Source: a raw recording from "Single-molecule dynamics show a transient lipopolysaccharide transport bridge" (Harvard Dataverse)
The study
The authors film single dye-labelled subunits of the machine that carries LPS from the inner to the outer membrane (LptA, B, C, D or E) in bacteria, inferred to be live Escherichia coli, to follow their movement and, in slower recordings, spot lifetimes. Some strains carry arabinose-inducible LptC variants; others receive an LpxC inhibitor.

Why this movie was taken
It is one of many repeat recordings, here the no-arabinose control for cells carrying inducible extra wild-type LptC. Yellow to white is labelled LptB, the cytoplasmic ATPase of the inner-membrane complex (tag and dye unknown). Blue is cell bodies from one inverted phase-contrast still taken about 24 s earlier and repeated in every frame, so it cannot show change and may be offset. TIRF lights only the coverslip side of cells. 150 frames, 0.10 s apart, 0 to 15.2 s of a 51 s recording; no stimulus. Field 30.7 µm, 0.080 µm per pixel, a spot-rich crop, smoothed, background-subtracted, fixed contrast, no bleach or drift correction. Spots can vanish by bleaching, blinking or leaving the lit zone; some may be dye on glass. Brightness and spot counts are not comparable between movies.

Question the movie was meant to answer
How do single LptB spots behave over time, and where, when extra LptC is not induced?

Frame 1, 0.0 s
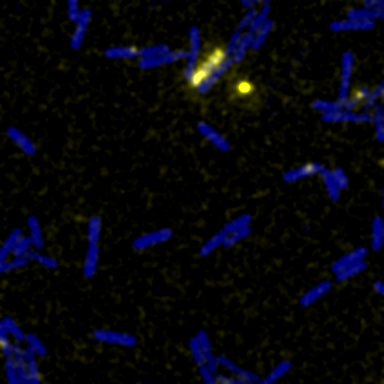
In these cells, presumably living *E. coli*, LptB is the cytoplasmic ATPase that powers LPS export. Known work places two LptB copies beneath LptF and LptG in the inner membrane; their ATP cycle pulls LPS from the bilayer and pushes it through LptC onto a periplasmic bridge of LptA, which reaches LptD/E in the outer membrane. A complex joined to that bridge should be held nearly still, whereas unbridged LptB2FG(C) should diffuse in the inner membrane, so the motion and persistence of an LptB spot can report on assembly. Without arabinose, extra LptC is not induced, so this recording gives the baseline.

At the start, visible LptB is sparse: most cells show no clear spot, and a few carry one compact focus, as in the cell with a spot near one end. These could be single labelled molecules, but one frame cannot show whether they are held or mobile. One cell is the exception, with signal along its whole length and strongest toward one pole; it probably took up excess dye, perhaps through a damaged envelope, or holds aggregated protein, so it is a poor guide to normal transport. The intense spot outside any cell outline is probably dye or debris on the glass.

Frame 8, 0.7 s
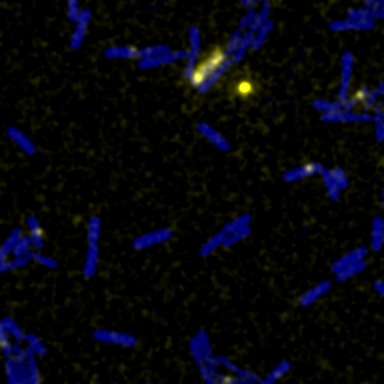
LptB splits into two behaviours over these 0.7 s. In several cells a single focus, such as the one near a cell end, stays within about its own width in every frame. A freely diffusing inner-membrane protein could typically cover a few tenths of a micrometre or more in this time, so these molecules are probably restrained, as expected of LptB2FGC docked on an LptA bridge, though dye stuck to the glass beneath a cell would look the same.

In the heavily labelled cell, the signal instead redistributes: the pole that was strongest dims by 0.2 s while the other half brightens, then it regains signal by 0.4 s. That weakens my aggregate suggestion. Shifts over micrometres in 0.1–0.2 s are too fast for a membrane complex and suggest soluble LptB or free dye, or many blinking molecules.

A new focus appears beside a small cell at 0.5 s and persists; it may be binding, dye recovery or entry into the lit zone.

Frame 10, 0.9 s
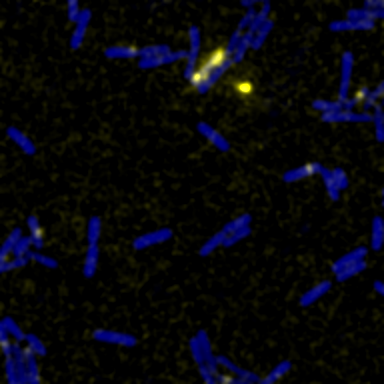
LptB's compact foci stay restrained: the molecule near one cell end and the one that appeared beside the small cell at 0.5 s keep their positions through 0.9 s, with only flicker-sized changes in brightness. For the second, about 0.4 s in one place fits capture at a docked complex better than a freely diffusing molecule crossing the lit zone, but dye on the glass is still possible.

The heavily labelled cell shifts its signal again. Its brighter pole weakens but keeps a focus, while the opposite half gains signal by 0.8 s and is strongest at 0.9 s. I earlier favoured soluble LptB or free dye, but a loosely attached cell rocking one end into the lit layer would give the same see-saw without long-range protein travel, and the fixed cell image could not reveal it. The bright object outside the cells looks briefly elongated, but its centre stays within a few hundredths of a micrometre, so firmly stuck dye or debris still explains it.

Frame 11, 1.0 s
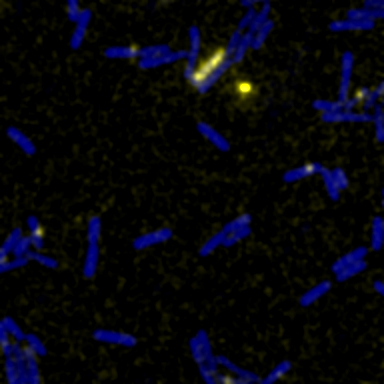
LptB in the heavily labelled cell becomes more evenly spread in this 0.1 s step: the focus at one pole and the patch in the opposite half both dim, while the stretch between them fills in. Simple end-to-end rocking should dim one end as the other brightens, so this step weakens the see-saw explanation I raised at 0.9 s, although rolling or settling of the whole cell could still do it. Soluble LptB or free dye could cross the roughly 2 µm between the patches in about this time, whereas a membrane-embedded LptB2FG complex could not. A large soluble pool would already look even, however, so the patchiness probably also involves few bright molecules, blinking or cell movement.

LptB's compact foci in other cells keep their positions, extending the evidence for restraint without separating docking on an LptA bridge from sticking to glass. The object outside the cells looks rounder again, so its elongation was brief.

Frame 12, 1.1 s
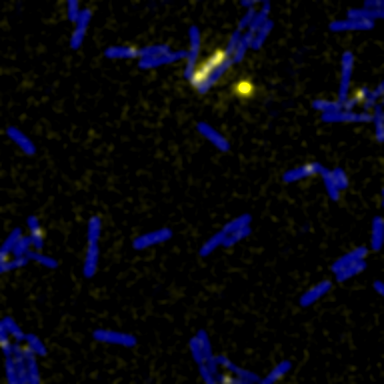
LptB's signal in the heavily labelled cell gathers toward both ends over this 0.1 s, so the more even spread at 1.0 s was brief. The focus near one pole strengthens while the opposite patch brightens and shifts about half a micrometre outward to its pole, with a weaker patch remaining between them. Both ends gaining together is not what simple rocking predicts. A single membrane-embedded LptB2FG complex would rarely travel that far in 0.1 s, but different molecules blinking on could mimic the shift. Fast-moving protein or free dye remains possible, and pausing at the poles is only a guess.

Elsewhere, LptB's foci along a single cell and within a neighbouring cluster keep their places, consistent with restraint. The focus beside the small cell, present since 0.5 s, dims without moving away, as does one along another cell. This could be blinking or a small change in depth, and one frame cannot establish bleaching or release from a docked complex.

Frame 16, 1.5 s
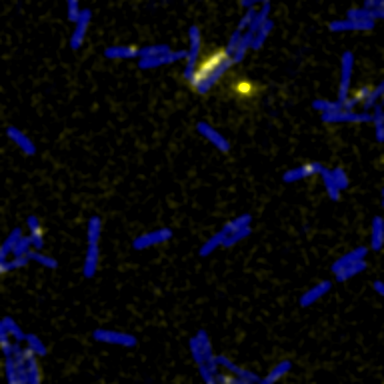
LptB near one cell end remains restrained through 1.5 s. The focus beside the small cell and the one along another cell, both dimmed at 1.1 s, brighten again in place. That argues against bleaching or release at 1.1 s and favours blinking or a small depth change. The molecules were probably held throughout, although a new one binding at the same site would look similar.

In the cell group at the edge of the field, a weak LptB focus in the gap between cells is lost at 1.2 s. From 1.3 s a focus about twice as bright lies roughly 0.7 µm away in a cell at the very margin of the view, shifts by a few tenths of a micrometre and is dimmer by 1.5 s. The difference in brightness and place makes a second molecule, perhaps one that diffused into view, more likely than capture of the first.

The heavily labelled cell favours one end at 1.2 s, shows signal at midcell as well as near both ends at 1.3 s, and by 1.5 s is brightest near midcell. The end pauses I guessed at 1.1 s therefore lack support; this mixed signal cannot reveal bridge docking.

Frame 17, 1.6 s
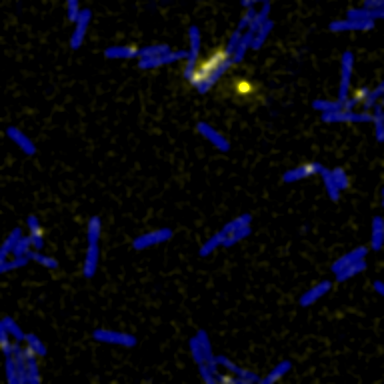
LptB stays held in the sparsely labelled cells. The focus near one cell end and the one along another cell keep their places through 1.6 s, while the focus beside the small cell dims slightly without moving. In a neighbouring cell group, one focus looks brighter and more compact at the same site, probably because of blinking, a small depth change or less motion blur during this exposure. A single frame cannot show tighter docking. The focus at the margin of the view, present since 1.3 s, is now gone, so it was a passing or blinking molecule and gives no sign of lasting capture.

In the heavily labelled cell, the two midcell patches weaken while a focus near one pole remains and becomes the brightest point. That polar focus was already present at 1.5 s, so no LptB need have travelled there. The cell probably contains at least one slow or held component within a changing pool, which makes purely soluble LptB or free dye an incomplete explanation. Trapped dye, aggregated protein or several blinking membrane molecules could all fit, so the focus is not evidence of bridge docking.

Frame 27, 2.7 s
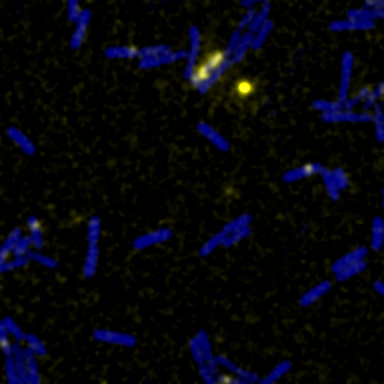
LptB now shows turnover alongside long-lived restraint. The focus by a cell end and the one at the field margin hold their places through 2.7 s, as expected of molecules held at an LptA bridge or stuck to glass. In contrast, the focus in the cell group near the field edge keeps its place and brightness to 2.3 s, is weaker at 2.4 s and is gone by 2.6 s. So abrupt a loss without prior movement fits a dye switching off at least as well as release of an LptB2FGC complex.

Beside the small cell, the focus disappears after 1.9 s, and one appears roughly 0.6 µm away at 2.7 s. A complex could be released, diffuse while blurred or dark, and be recaptured, but a second molecule is equally possible.

In the heavily labelled cell, the polar focus fades after 1.9 s and signal reorganises toward midcell and the opposite half, weakening my 1.6 s case for a lasting held component. A faint spot outside cells at 2.7 s, probably dye, shows that not every spot is cellular LptB.

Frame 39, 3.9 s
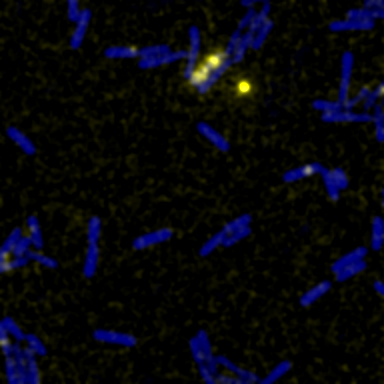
LptB shows long holding and, in places, visible movement. The focus near one cell end stays in place through 3.9 s, as expected of a bridge-docked LptB2FGC or of dye on glass. The focus along another cell does the same, until in the last frame it sits about 0.15 µm off its site. On a short cell in the crowded group, a focus travels about 0.4 µm between 2.7 and 2.9 s and is seen on the way, then dims from 3.0 s and lingers faintly near one place. That pace suits an unbridged complex diffusing in the membrane, although the faint remnant could be another molecule. In a cell at the field margin, another focus holds until 3.2 s, appears dimmer about 0.3 µm nearer the margin at 3.3 to 3.5 s, and is then gone. It may have come loose and slid out of view, so bleaching in place is not the only explanation. Nearby, a focus strengthens from 3.5 s.

In the heavily labelled cell, one focus keeps nearly the same place from 3.1 to 3.9 s while signal in the other half keeps redistributing. This partly restores the slow component I doubted at 2.7 s, but crowding prevents calling it docked LptB.

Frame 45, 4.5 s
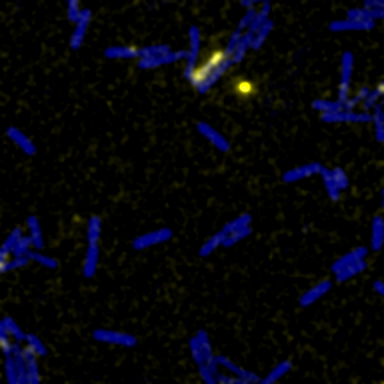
One LptB molecule held for almost four seconds now comes loose: the focus along a cell that joins a small cluster leaves its place from 4.0 s and wanders 0.2 to 0.4 µm from it, dimming as it goes, before it is lost at 4.5 s. While held it shifted by only about 0.05 µm between frames, little more than the position error, so this is real movement along the cell. Release of an LptB2FGC complex from its LptA bridge would do this, and bleaching in place would not; dye fixed to the glass is also unlikely at this site. Motion blur or movement out of the lit layer can explain the dimming without a second dye. The final disappearance could still be a dark state or bleaching. The focus near another cell's end stays, as does the one at the field margin.

In the heavily labelled cell, LptB signal gathers toward both ends from about 4.1 s, and one end patch stays near its pole to 4.5 s. The focus I called slow at 3.9 s dims, and signal in that half ends up about 0.4 µm farther outward, so a fixed component there again looks doubtful.

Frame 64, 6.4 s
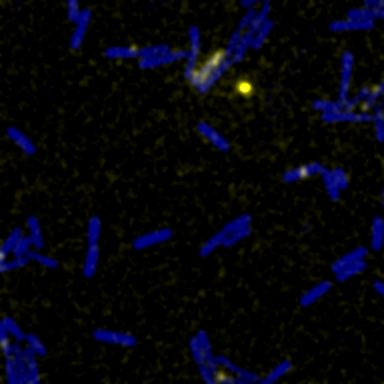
LptB moves and then stops in the sparsely labelled cell joined to a small cluster. After a dark gap, a weaker focus returns at 4.8 s and wanders over about 0.3 µm through 5.8 s, starts back along the cell at 5.9 s, and from 6.0 s sits in a new place roughly half a micrometre away, where it is brighter and nearly still to 6.4 s. This is what an unbridged LptB2FG(C) complex diffusing in the membrane and then being captured should look like, slower motion sharpening its spot. The wandering begins close to where the loosened molecule was lost at 4.5 s, no two foci are lit together, and the spot has the same brightness when held before and after, so one molecule is the simplest reading. The last step, over 0.4 µm in 0.1 s, is long for a membrane complex, so a second molecule taking over remains possible.

In the cell group near the field edge, another focus enters at 5.3 s, moves about 0.7 µm and settles from about 5.8 s, a second candidate capture. The focus near another cell's end keeps its place past 6 s, so it remains restrained, or is stuck dye.

In the heavily labelled cell, signal still redistributes between the halves: a compact focus is strong at 6.1 s but gone at 6.4 s, when the whole cell is dimmer.

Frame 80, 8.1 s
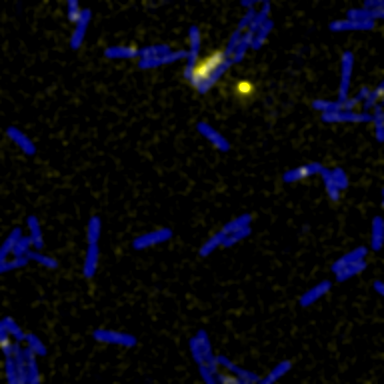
LptB's brighter focus in the cell joined to a small cluster, at its new site since 6.0 s, stays there through 8.1 s. About 2 s in one place, after visible wandering, fits an LptB2FGC complex captured on an LptA bridge better than a brief pause in diffusion. The dimmer focus near another cell's end also persists.

Other molecules move. The focus that settled in the cell group near the field edge by 5.8 s leaves its place after about 6.7 s, travels some 0.6 µm back toward the margin and is gone from view after 7.2 s, so its stop lasted only about a second. A focus at the opposite margin of the field is lost by 6.5 s without a visible departure. In a cell at another margin, a focus appears near 7.1 s, drifts a few tenths of a micrometre, goes dark by 7.7 s and returns from 7.9 s about 0.5 µm along the cell. Its changing position suits a diffusing, blinking complex better than one held molecule.

The heavily labelled cell shifts signal between halves, then brightens markedly by 8.1 s with a strong patch in one half. This recovery makes bleaching an insufficient explanation for its dimming at 6.4 s and favours blinking, movement in depth or mobile protein.

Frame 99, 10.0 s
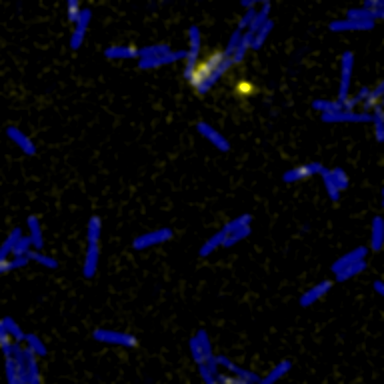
LptB in the cell joined to a small cluster is still held: its focus has kept its new site from 6.0 to 10.0 s, with flicker. About 4 s in place strengthens the case for restraint by a bridge-docked LptB2FGC complex. The dimmer focus near another cell's end also persists.

In the cell at the field margin that lit up earlier, LptB diffuses openly: its focus runs about 0.9 µm along the cell between 8.2 and 8.7 s, reaches the margin of the view near 9.0 s and is back by 9.8 s. A to-and-fro path of this speed is expected of an unbridged inner-membrane complex. At another margin, a focus that had kept its place since the start shifts about 0.4 µm at 9.5 to 9.6 s, which may be release from a bridge.

A new focus appears at the tip of a previously dark, isolated cell, bright at 9.1 s, faint at 9.4 s, bright again at 9.7 s and weaker at 10.0 s within about 0.3 µm. An unbridged complex may have been captured there, but recovery from a dark state or entry into the lit zone is equally possible.

The heavily labelled cell's strong patch lasts to 8.5 s, then spreads. By 10.0 s the cell is dimmer, with uneven patches mainly in the same half.

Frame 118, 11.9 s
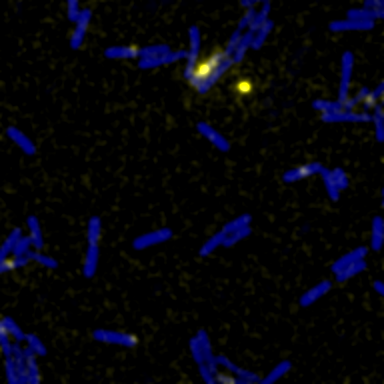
LptB at the tip of the isolated cell that lit up at 9.1 s goes dark and returns: its focus fades by 10.8 s, is missing at 11.0 and 11.3 s, then flickers back at the tip from 11.5 s and is clear at 11.9 s. Blinking of one molecule explains this more simply than release and recapture, although the spot shifts by more than the tightly held foci do, so it may be roaming within the cell pole. Short losses elsewhere need not mean an LptB2FGC complex left its bridge.

LptB in the cell joined to a small cluster keeps its site to 11.9 s, now nearly 6 s, and the dimmer focus near another cell's end persists. By contrast, a focus seen from 10.3 to 10.8 s in another cell moves about half a micrometre out to the cell tip before it is lost, as an unbridged complex would. The roaming focus at the field margin keeps moving and is gone after 11.1 s.

In the heavily labelled cell, a focus near midcell stands out from 10.3 s, strengthens, and is intense and nearly fixed from 11.1 to 11.9 s. Several molecules clustering, aggregated protein or movement toward the glass could produce it; its brightness, well above the single foci elsewhere, makes one docked complex unlikely.

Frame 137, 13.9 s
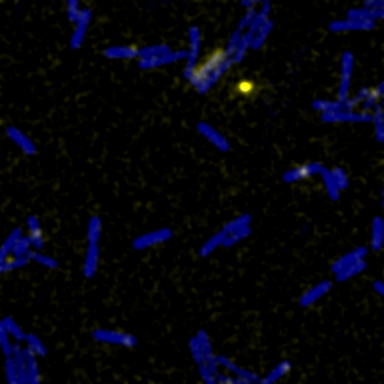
LptB in the heavily labelled cell loses its midcell concentration. The intense focus stays near one place from 11.9 s, with a second focus in the other half at about 12.1 to 13.0 s, then shrinks from 13.5 s and is gone by 13.8 s, leaving dimmer, more even signal along the cell. A bright focus that lasts over 2 s and goes through intermediate brightness within about 0.3 s suggests several dyes bleaching or blinking, or a small cluster dispersing or leaving the lit layer; a stable aggregate now looks less likely.

LptB in the cell joined to a small cluster keeps its site for nearly 8 s, still fitting an LptB2FGC complex on an LptA bridge. On the short cell in the crowded group, a faint focus at 12.3 s moves about 0.4 µm while it sharpens, and from 12.5 s it holds one site to 13.8 s. Blurred while moving and bright once stopped, it is a good candidate for a complex being captured. The isolated cell's tip focus is steady from 11.9 to 13.1 s, dims at 13.2 s and by 13.9 s lies about 0.4 µm inward, so this molecule may be leaving the tip, and blinking alone no longer explains it. Another cell's tip lights only at 13.9 s, too late to judge whether it is held.

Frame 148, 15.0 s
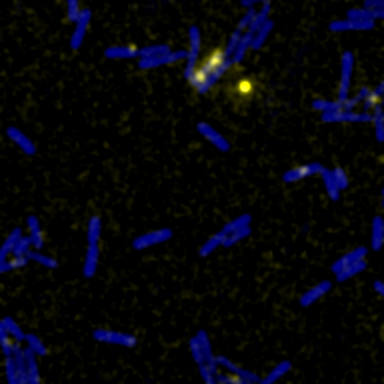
LptB in the isolated cell leaves its tip: the focus, already about 0.4 µm inward at 13.9 s, moves to about 0.7 µm from the tip site, brightens there to 14.5 s, then drifts back toward the tip as it fades by 15.0 s. A smooth out-and-back path suits one complex diffusing in the membrane better than two blinking dyes. On the short cell in the crowded group, the focus held since 12.5 s shifts about 0.4 µm toward the cell edge from 14.2 s, dims by 14.6 s and lingers faintly, so here loss is preceded by movement, as release from a bridge would predict. A neighbouring focus also travels about 0.6 µm along its cell from 14.1 to 14.7 s before it is lost. The focus that lit another cell's tip at 13.9 s is gone by 14.1 s, so it gives no evidence of lasting docking.

LptB in the cell joined to a small cluster keeps its site, now for about 9 s, as expected of a docked LptB2FGC complex. The dimmer focus near another cell's end flickers but persists.

In the heavily labelled cell, signal is spread to 14.1 s, one half gains a patch at 14.3 s that stays to 15.0 s, and a second focus strengthens in the other half. Both halves gaining argues against simple rocking, and the recovery means permanent bleaching cannot explain the 13.9 s loss by itself.

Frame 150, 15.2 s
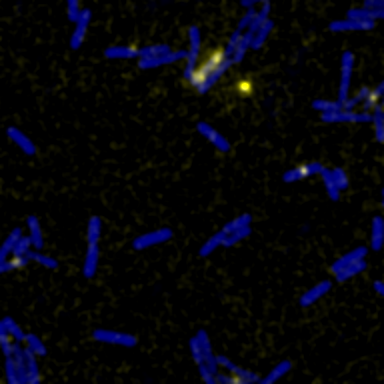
LptB's held foci stay put over this last 0.2 s. The molecule in the cell joined to a small cluster looks sharper by 15.2 s but has not moved, and the one near another cell's end is weaker yet still present, having kept its place with flicker since the start. In the cell group at the field edge, a weak focus brightens as it shifts about 0.3 µm, so a mobile molecule slowing down or a change in depth is likelier than new docking.

In the heavily labelled cell, the focus in one half sits about 0.3 µm farther toward its pole from 15.1 s, while the other focus broadens and dims, so the two concentrations seen at 15.0 s were brief. Mobile protein, blinking or cell movement still fit.

Without induced LptC, then, LptB exists in two states here: restrained for seconds, or wandering along the cell, and some foci pass from one to the other. That fits LptB2FGC joining and leaving LptA bridges. Foci that never moved could still be dye on glass, and many losses cannot be separated from bleaching or blinking.

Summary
In *E. coli*, known work shows that the LptB ATPase drives LPS out of the inner membrane through LptF/G and LptC onto an LptA bridge to LptD/E. Bridge-joined complexes should be nearly still, while unbridged ones should diffuse. Both behaviours, and switches between them, are visible here. One focus near a cell end stayed, with flicker, from 0.0 to 15.2 s. In a cell joined to a small cluster, one focus held to 3.8 s, wandered and dimmed from 3.9 to 4.4 s, was dark to 4.7 s, returned mobile from 4.8 to 5.9 s, and then held about half a micrometre from its first site from 6.0 to 15.2 s. A focus at the field margin held until about 9.4 s and then shifted. Another roamed up to a micrometre along its cell (7.9 to 11.1 s), and one at an isolated cell's tip (9.1 s onward) blinked, then moved 0.7 µm inward by 14.5 s. One heavily labelled cell redistributed its signal throughout, with a midcell focus that was distinct from 10.3 s, intense from 11.1 s and gone by 13.8 s. It probably does not represent normal transport.

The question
Partly. Without induced LptC, most cells show no clear LptB spot. Held foci stay within about 0.1 to 0.2 µm for one to 15 s, with no growth of displacement over time (compare 0.0, 1.1 and 3.5 s, then 10.0 and 15.2 s). Mobile ones travel 0.4 to 1 µm; the fastest spread at roughly 0.15 µm² per second, close to the 0.13 measured for another *E. coli* inner-membrane protein, TatA (PMC4276291). Foci lie at cell ends, along cell bodies and in crowded groups, with no pattern I can establish. Departures with visible movement near 3.9, 9.5 and 14.2 s suggest release from a bridge, whereas the loss at 2.5 s, with no prior movement, could be bleaching. Foci that never move could be dye on glass: in a replicate with induced LptC, spots outside cells are just as still. Fixed outlines cannot exclude some cell movement, and I cannot give a bound fraction. The effect of LptC needs comparison across the recordings.

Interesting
1. In the cell joined to a small cluster, LptB holds, wanders and holds again at a second site. It is equally bright at both, and no two foci are ever lit together. One complex probably left one bridge and joined another. Moderate confidence, since the dark gap and a long last step (over 0.4 µm in 0.1 s) leave room for a second dye. Test: faster tracking with a steadier dye, compared with LptA-depleted cells.

2. Mobile LptB may move at more than one speed: the roaming focus at the field margin spread about three times faster than the one wandering between sites at 4 to 6 s. Slower ones might carry LptC or part of an LptA chain. Very low confidence from so few short paths. Test: measure many mobile paths with LptC depleted or induced.

3. One cell carries far more signal than its neighbours and keeps rearranging it. A damaged envelope admitting dye, or unusually abundant LptB, could explain this. I am moderately confident that it is atypical, not why. Test: add a membrane-integrity stain, image live outlines, and label cells lacking the tag.

